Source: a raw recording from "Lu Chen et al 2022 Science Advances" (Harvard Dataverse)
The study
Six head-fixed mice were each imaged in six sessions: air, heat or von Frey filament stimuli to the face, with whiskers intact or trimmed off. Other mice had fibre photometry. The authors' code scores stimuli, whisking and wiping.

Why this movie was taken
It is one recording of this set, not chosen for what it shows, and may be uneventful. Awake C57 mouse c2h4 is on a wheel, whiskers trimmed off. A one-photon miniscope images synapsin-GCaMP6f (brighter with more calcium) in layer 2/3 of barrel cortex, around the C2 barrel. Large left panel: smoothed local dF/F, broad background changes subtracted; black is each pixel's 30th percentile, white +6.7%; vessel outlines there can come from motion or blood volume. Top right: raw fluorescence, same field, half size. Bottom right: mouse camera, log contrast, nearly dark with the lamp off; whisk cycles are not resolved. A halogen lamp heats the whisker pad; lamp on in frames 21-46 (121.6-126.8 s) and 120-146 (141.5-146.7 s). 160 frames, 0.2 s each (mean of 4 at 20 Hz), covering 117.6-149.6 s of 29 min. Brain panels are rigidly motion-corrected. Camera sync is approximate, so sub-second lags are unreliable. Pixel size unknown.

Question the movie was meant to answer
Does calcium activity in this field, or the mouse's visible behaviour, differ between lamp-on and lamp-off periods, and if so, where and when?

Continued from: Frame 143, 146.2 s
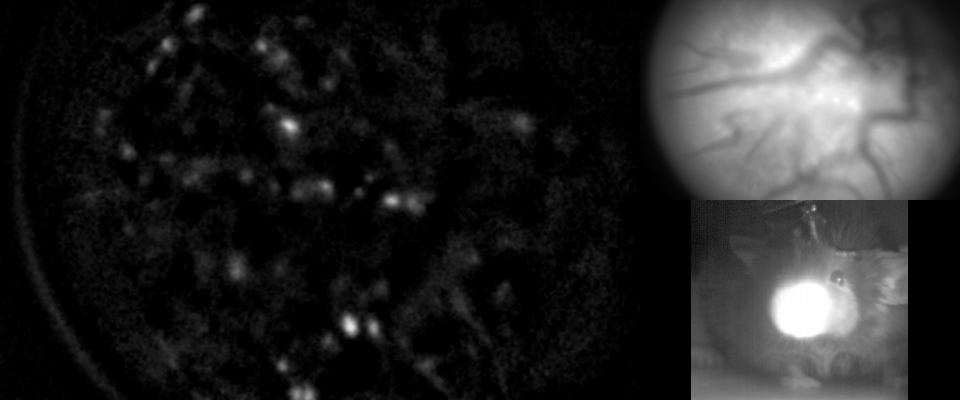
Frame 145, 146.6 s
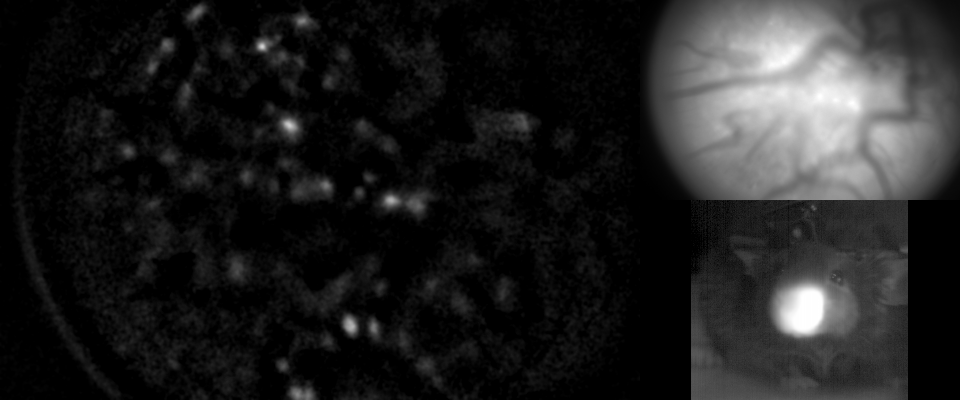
Layer 2/3 activity carries largely unchanged into the second lamp-off, with no immediate off-response. The lower pair dims slightly, its brighter member most, and the upper left-side cell and central pair hold or fade a little. Calcium left from earlier spikes could account for this over 0.4 s. The exception is a small spot near the upper edge that brightens steadily, probably a cell beginning to spike, although its rise began around the body shift as well as just before the light faded.

Vessel-like streaks on the quieter side weaken while a blurred V forms above the lower pair and a spot beyond the centre smears sideways, so movement or blood-volume change is still redistributing signal. The fur behind the head becomes hard to see as the light fails, so whether the mouse settles back is unclear; no wipe is evident. Activity broadened about half a second after the first lamp began to fade, so the next second tests whether that repeats.

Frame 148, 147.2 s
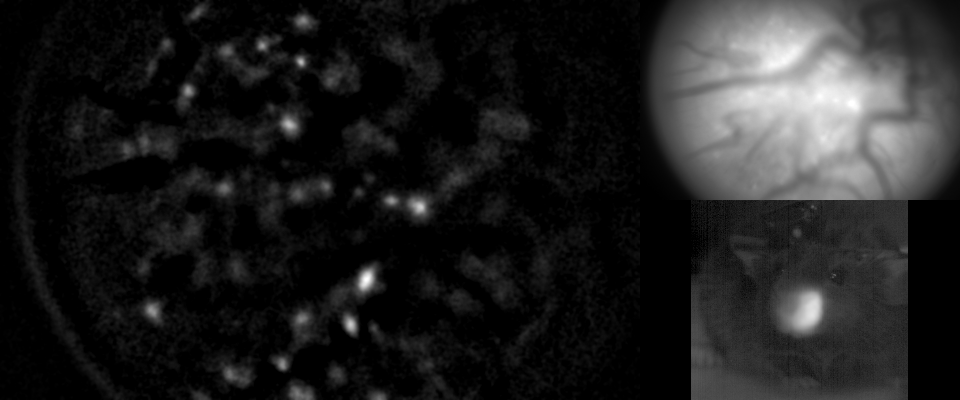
Layer 2/3 activity broadens again about half a second after the lamp starts to fade, much as it did after the first heating. By 147.0 s, spots rise almost together above the lower pair, in the lower-left group, along the lower edge and near the upper edge, and most hold at 147.2 s. The lower-left and lower-edge spots are faintly visible in raw fluorescence, favouring real calcium entry from brief spike bursts.

A shared input at lamp-off is possible, from cooling skin or changing light, but the paw movement just before is another candidate and two trials cannot exclude coincidence. Vessels darken by about 1.5% relative to neighbouring tissue between 145.8 and 147.2 s, and diffuse patches strengthen in the same step, as in the earlier abrupt rise under the first lamp. The lower pair also changes abruptly, one member nearly vanishing and the other becoming narrower and tilted, so brain displacement or blood-volume change probably alters some signals. The spot above the pair grows out of the blurred V and is less certain. The mouse shows no wipe; fading light hides most of its posture.

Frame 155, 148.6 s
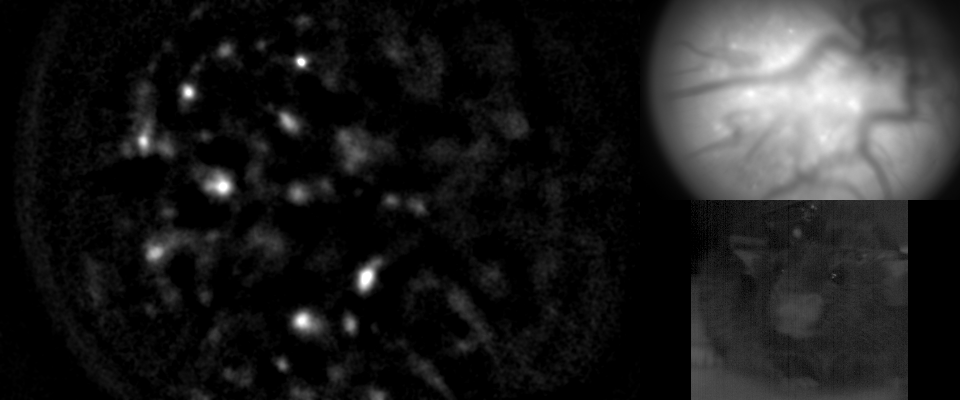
A second set of layer 2/3 neurons begins firing 1.5–2 s after the lamp starts to fade, while much of the first lamp-off group quietens, and bright local signal covers more area at 148.6 s than at any other time in the excerpt. The lower-left cell and the brighter central cell dim by 148.2 s, consistent with calcium clearing after a brief burst, as happened after the first heating. Little new appears until 147.8 s. By 148.2 s a left-side cell brightens quickly and, with one in the lower group, climbs through 148.6 s; cells nearer the left and upper edges strengthen too, and another emerges by 148.4 s. The left-side cell shows in raw fluorescence, favouring repeated spiking.

The spot above the lower pair stays bright and compact as the blurred V around it weakens, so it is more probably a real cell. The lens-rim arc fades while vessel-like streaks appear on the quieter side, implying renewed displacement or blood-volume change.

The mouse shifts its ear, fur, body outline and paw slightly at 147.4 s, just before this wave, with no wipe. Movement or arousal is therefore as good an explanation as cooling skin, and spontaneous turnover remains possible, since comparable firing arose long after the first lamp-off.

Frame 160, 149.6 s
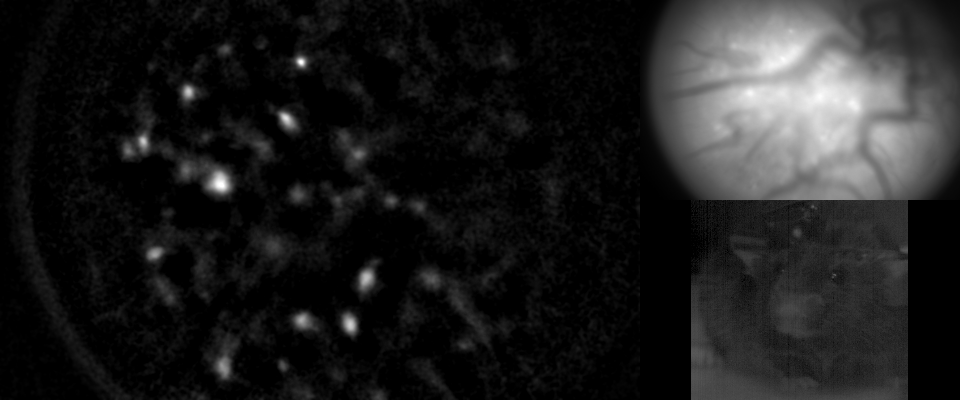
The second wave of layer 2/3 firing after lamp-off now tapers unevenly. The spot above the lower pair and a cell in the lower group dim steadily in place over about a second, as expected when calcium clears; this supports the former being a real cell. The left-side cell stays bright, implying repeated spiking, while the surviving member of the lower pair brightens again by 149.4 s. A spot near the lower edge emerges from a blurred streak at 149.6 s, but its source is uncertain.

The mouse neither wipes nor visibly changes posture, though the image is dark.

Across this excerpt, local activity rises during both heatings, about 1.5 s after the first light onset and about 3 s after the second, in largely different cells. Rises as large also occur without light, so on average the two states do not differ here. Local signals have broad background changes removed, so they cannot by themselves exclude a uniform rise; raw fluorescence climbs during both heatings but as far or further in the dark. Small body movements occur with the lamp on and off, and none is tied to heat.

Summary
Layer 2/3 neurons of barrel cortex fire sparsely and in turns, and GCaMP6f reports the calcium that enters with their spikes. Before the lamp, the active set was already changing within seconds (117.6–121.4 s). In the first heating, local activity rose widely about 1.5 s after light onset, and a left-hand group peaked near 124.8 s and faded slowly, probably through repeated spiking. More cells joined at 126.9 s. Equally extensive firing came without the lamp, in a left-side group at about 132–136 s that waned by 140.1 s. The mouse then moved at 140.9–141.1 s as firing picked up, just before the second light. In that heating, central cells drove a rise to 144.8 s, followed by a lower pair at 146.0–146.2 s while the mouse slid its forepaw. Activity broadened at 147.0 s and peaked at 148.6 s, after another small body shift. Heat should reach this cortex through trigeminal endings and thalamus, but ongoing activity and movement overlap with any such input. In other recordings, noxious heat on the whisker pad drove few layer 2/3 cells in the barrel field, and more in the neighbouring dysgranular zone [PMC9243138].

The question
The movie answers this partly. Averaged over lamp-on and lamp-off time, local activity here does not differ. Both heatings contain a delayed rise (122.6–123.4 s and 143.8–144.8 s), in largely different cells, but rises as large occur off-lamp (129.7, 134.1, 148.6 s). Raw fluorescence climbs 3–4% in the heatings and as much or more in the dark. Set beside five other heat sessions, local signal 1–5 s after light onset exceeded the pre-light level at all 12 onsets, by about 0.9 standard deviations on average, more than at random times (p about 0.003). The broadening after lamp-off (126.9 and 147.0 s) was not reproduced: over 12 lamp-offs the mean change was near zero. A small delayed heat-period response is therefore plausible, but no heat-free control separates heat from light, arousal or movement. No wiping was seen. Small body movements occurred with the lamp on (123.4, 142.8, 145.4–146.2 s) and off (128.5, 140.9, 147.4 s); poor lamp-off visibility prevents a fair behavioural comparison.

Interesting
1. A delayed rise about 1.5–3.5 s into the light recurs across sessions although individual cells differ between the two heatings here. This could be warming skin, or arousal and movement provoked by it. Confidence is moderate that it follows lamp onset, low that heat itself drives it. Aligning all trials to skin temperature, with running measured and a heat-blocked light control, would test it.

2. The same elongated left-side source, matched in place and shape, flares at 118.6, 128.3, 132.3 and 141.8 s, with and without the lamp, and neighbours stay active for seconds (123.8–129 s and 132–139 s). This could reflect local ensembles sharing input or recurrent excitation. I am fairly sure of the repeated and sustained signals, less sure of the coupling, since one-photon light mixes nearby sources. Two-photon imaging, source extraction and targeted stimulation of single cells would test it.

3. Three abrupt field-wide steps (123.2, 129.7 and 147.0 s) coincide with vessels darkening by about 1.5% relative to adjacent tissue. Dilation or a focus shift would do this and create apparent local rises; activity-independent GFP imaging shows that vessel changes can mimic neural responses [PMC12119086]. The vessel outline at 140.1 s is the reverse: vessels dim less than tissue, without gaining light. Confidence is moderate that part of each step is not calcium. Vessel diameter and calcium-independent reflectance measured alongside GCaMP6f would test it.

